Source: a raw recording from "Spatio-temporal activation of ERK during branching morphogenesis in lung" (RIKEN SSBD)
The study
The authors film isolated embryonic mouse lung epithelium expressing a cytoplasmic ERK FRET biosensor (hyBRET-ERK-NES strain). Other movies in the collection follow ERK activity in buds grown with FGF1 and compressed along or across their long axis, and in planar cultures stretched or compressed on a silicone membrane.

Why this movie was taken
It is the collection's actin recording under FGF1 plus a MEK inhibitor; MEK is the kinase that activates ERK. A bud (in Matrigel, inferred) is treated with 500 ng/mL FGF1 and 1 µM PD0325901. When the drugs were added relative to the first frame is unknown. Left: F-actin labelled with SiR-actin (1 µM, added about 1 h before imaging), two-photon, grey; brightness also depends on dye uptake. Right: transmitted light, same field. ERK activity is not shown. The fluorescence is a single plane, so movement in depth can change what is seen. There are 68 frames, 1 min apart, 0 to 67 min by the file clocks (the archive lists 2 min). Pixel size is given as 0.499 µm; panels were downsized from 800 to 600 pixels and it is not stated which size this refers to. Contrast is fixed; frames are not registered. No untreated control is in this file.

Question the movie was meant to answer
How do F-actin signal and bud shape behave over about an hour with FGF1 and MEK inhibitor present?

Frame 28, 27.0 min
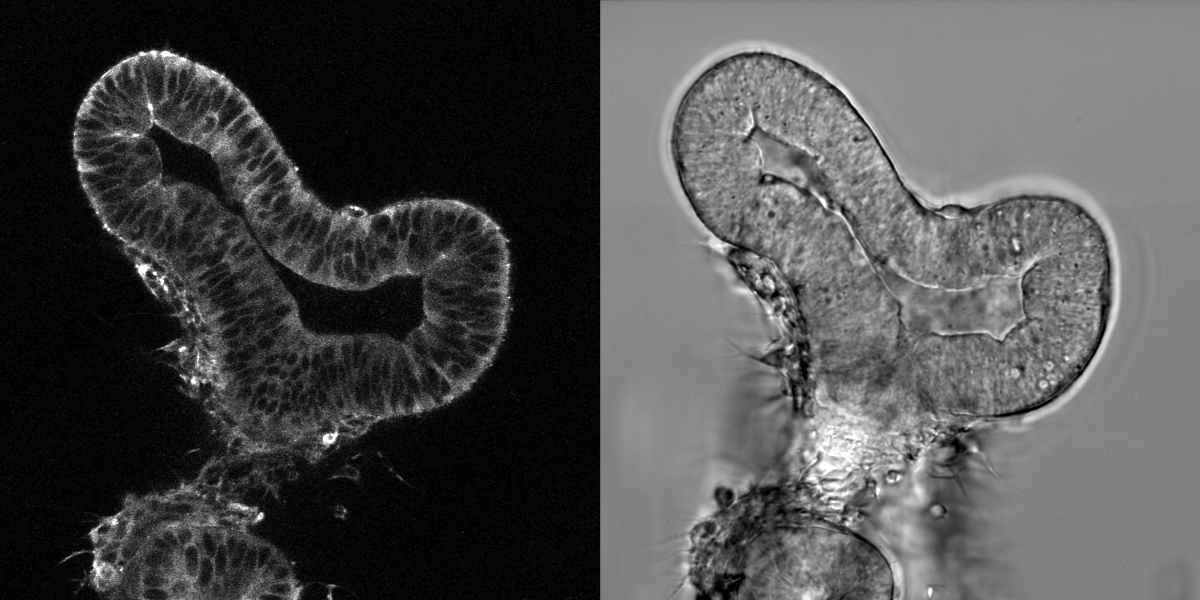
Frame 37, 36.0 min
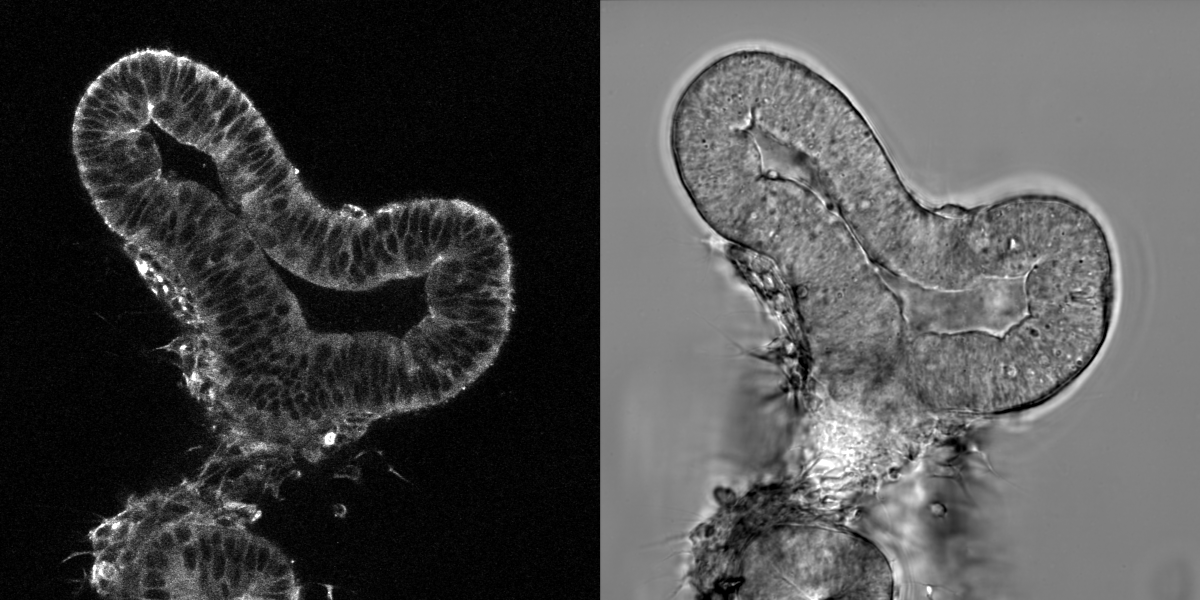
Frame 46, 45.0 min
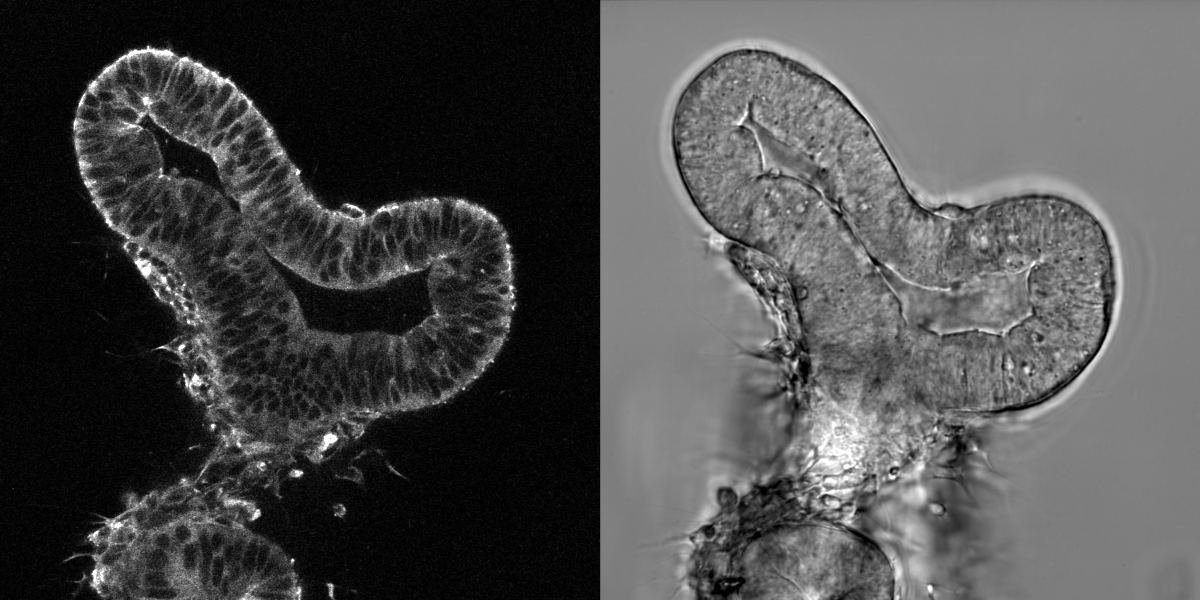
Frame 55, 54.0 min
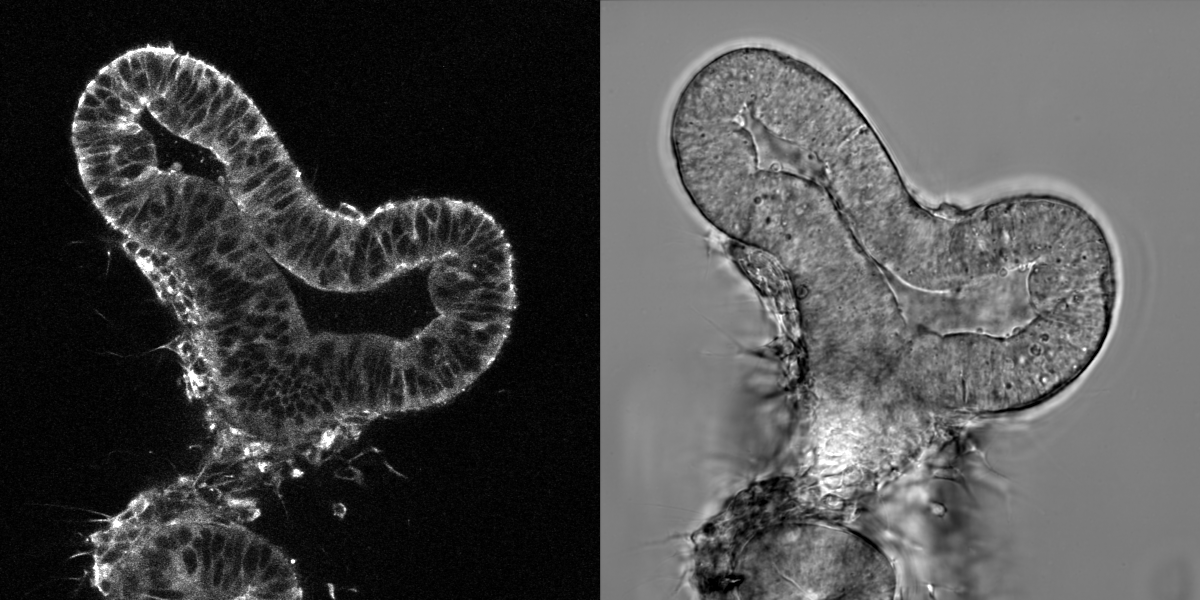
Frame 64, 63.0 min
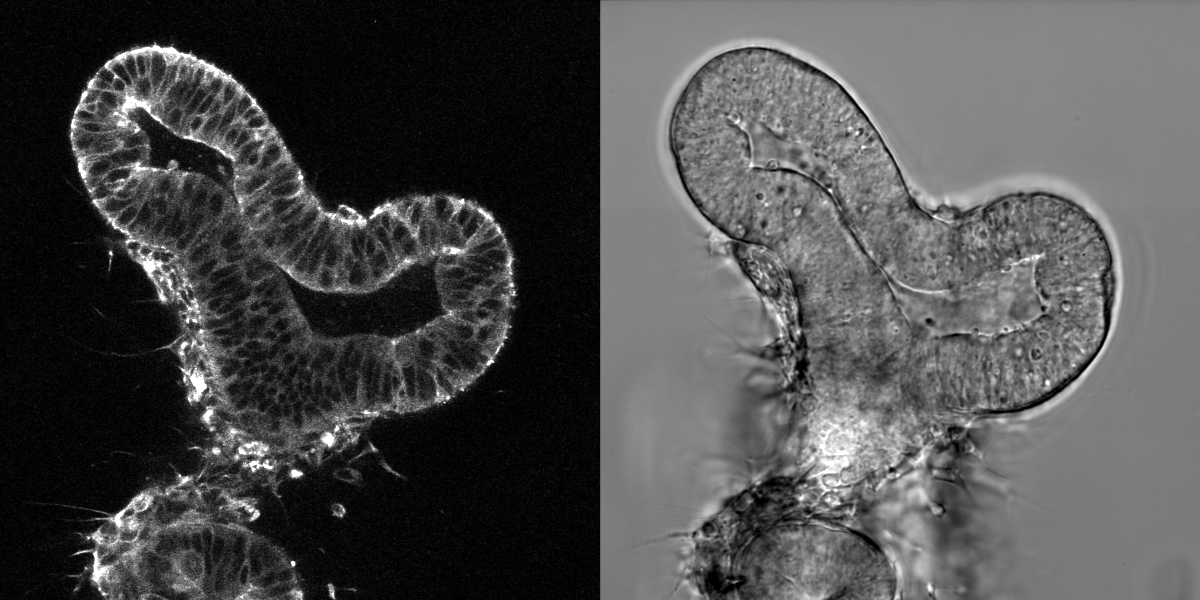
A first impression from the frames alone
Apical F-actin builds up while MEK inhibitor is present. Frames: the apical edge is barely distinct from the wall at 0 min. It becomes a line beneath the cleft by about 27-36 min and along the far pocket by 36-45 min, and the lining of the far tip is the brightest epithelial structure by 63 min. Prior knowledge, recalled and to be verified: published work on this system reports that ERK promotes actin polymerization mainly on the apical side. A rise with MEK blocked would then be the opposite of the simple expectation. Inference: an ERK-independent FGF output, a Rho/myosin response, incomplete MEK block, or slow probe arrival or probe-driven stabilization could cause it.

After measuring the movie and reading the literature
Actin dye brightens widely, most at distal apex
In one lung bud given FGF1 and a MEK inhibitor, the actin dye brightens along much of the distal inner surface, often more than on the outer surface, but stroma and a lone cell in the gel brighten too, and with no control or ERK reading the movie cannot say whether this is actin build-up or dye and imaging effects.

The tests that would decide this cannot be run: there is no dye-only, FGF1-only or inhibitor-only bud, no ERK readout, no depth stack and no second actin marker. What follows describes one bud.

The inner, lumen-facing surface does brighten. Comparing the last eight frames with the first eight, the apical peak gains more than 10% in 12 of 19 sectors around the two lumen pockets and falls below 0.75x in three. By region the gain is 1.83-fold at the far tip, 1.64 along the upper roof, 1.26 in the far lobe and 1.19 beneath the cleft. The line becomes visible at about the stated times.

It is not only apical. The basal edge gains 1.24 to 1.58-fold in five regions, and beneath the cleft and on the floor it gains more than the apical edge. In sectors where both could be measured, apical wins in 8 of 12 and basal in 4. Basal pixels clip more, so that count leans apical. Stroma and a solitary cell brighten too, though the solitary cell changes from a patch to a ring and may be entering the plane. The tip lining ties with the basal edge rather than being the brightest structure, and apical contrast in the far lobe and beneath the cleft peaks and then drops.

The leading account is dye still accumulating, seen through a changing section, at about 45%. In chick embryos SiR-actin rises over hours and reaches deep tissue slowly (PMC8303455); here it was added about an hour before imaging, and the cell pattern decorrelates over 48 min. Two measurements go against simple uptake: the rise accelerates (0.037, 0.168, 0.233 grey levels per min by thirds), and most measurable sectors gain more on the side away from the medium. The proximal wall gives mixed results, so I no longer claim that covered tissue stays flat. Acceleration fits condensation of actin by the probe itself (PMC12684325), about 20%. A true distal, ERK-independent actin response also has about 20%; the specific form in which distal apical actin outpaces basal gets 15%.

Neither the 'opposite of expectation' reading nor an artefact is shown. The claim about ERK and apical actin in the source paper is unverified, because that paper was not found. Next test: pre-equilibrated dye-only and FGF1-only buds imaged as stacks, with phalloidin-fixed buds at 0 and 60 min.

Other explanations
1. Real ERK-independent distal F-actin assembly (about 20%). For: apical gain exceeds basal in 8 of 12 sectors, up to 2.12 v 1.11; tip box 2.5x v 1.5x; bright wedge-like pockets at the tip. Against: basal wins in 4 of 12; apical falls in 3 of 19; stroma and isolated cell also brighten; contrast in the far lobe and cleft peaks then falls. Needs ERK readout, FGF1-only and dye-only buds: none available.
2. Probe-driven stabilisation or condensation by 1 uM SiR-actin (about 20%). For: acceleration, brightening of unrelated cell types, increasingly sharp cortex in the isolated cell, late blebs/vesicles; SiR-actin condensed F-actin in HeLa within a 0.04-10 uM, 6 h test (PMC12684325). Against: MCF-7 viability unaffected; no dose series here.
3. MEK-inhibitor-induced contractility (about 8%). MEK inhibition sped early Xenopus wound closure and ERK regulates myosin-2 phosphorylation there (PMC3820245). No myosin or force readout here.
4. Depth movement or oblique cuts alone (about 7%). For: decorrelation; non-monotonic contrast; isolated cell's bright area grows 103 to 242 px and it changes from a patch to a ring, so it may be moving into plane and is not a clean dye control. Against: the neighbouring bud decorrelates equally (0.06) without brightening.
Incomplete MEK block is a variant of 1 and is untestable. Uniform gain change is excluded as sufficient because some areas fall.

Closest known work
Nearest: PMC8303455 (passages opened), SiR-actin in live chick embryos; same - signal rises for hours, access limits staining; differs - chick, 50-240 nM, no FGF or inhibitor. What is left beyond it is only the uneven apical/basal gain in a lung bud, uncontrolled.
PMC12684325 (passages opened): SiR-actin stabilises and at high dose condenses F-actin; cell lines.
PMC11364422 (passages opened): mesenchyme-free mouse lung epithelium, ERK rises with curvature under FGF10; no PD0325901 match in the passages retrieved.
PMC10281517 (passages opened): human lung tip organoids, PD0325901 for 4-7 days alters columnar shape; FGF7 activates ERK and AKT; no hour-scale F-actin series in the passages seen.
PMC3820245 (passages opened): ERK and PI3K control different actin structures in Xenopus wounds.

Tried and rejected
Fixed-depth bands discarded: the basal band drifted outward and a false lumen entered the proximal mask. Replaced by peaks along lumen normals, fixed boxes and sectors. My earlier argument that exposed tissue gains and covered tissue does not is withdrawn as a rule: the proximal measurements disagree (0.93x apical, 43 to 38 patch, but 1.22x mean in a larger core box that may include moving stroma or lumen edge), and the exposed far lobe gains less than the tip. The isolated cell is kept only as weak evidence. A lumen-area fall (9463 to 6313 px) is not claimed as contraction: single plane, threshold-based, smaller change in transmitted light. Averaging: 3-frame means and light blur cannot create the grey-level rise, but taking the maximum along a normal rewards sharper focus, so better focus or a squarer cut could inflate apical gain. Fixed contrast clips bright late pixels, chiefly basal, which favours an apparent apical excess. Single-plane excerpting could produce the local rises and falls.

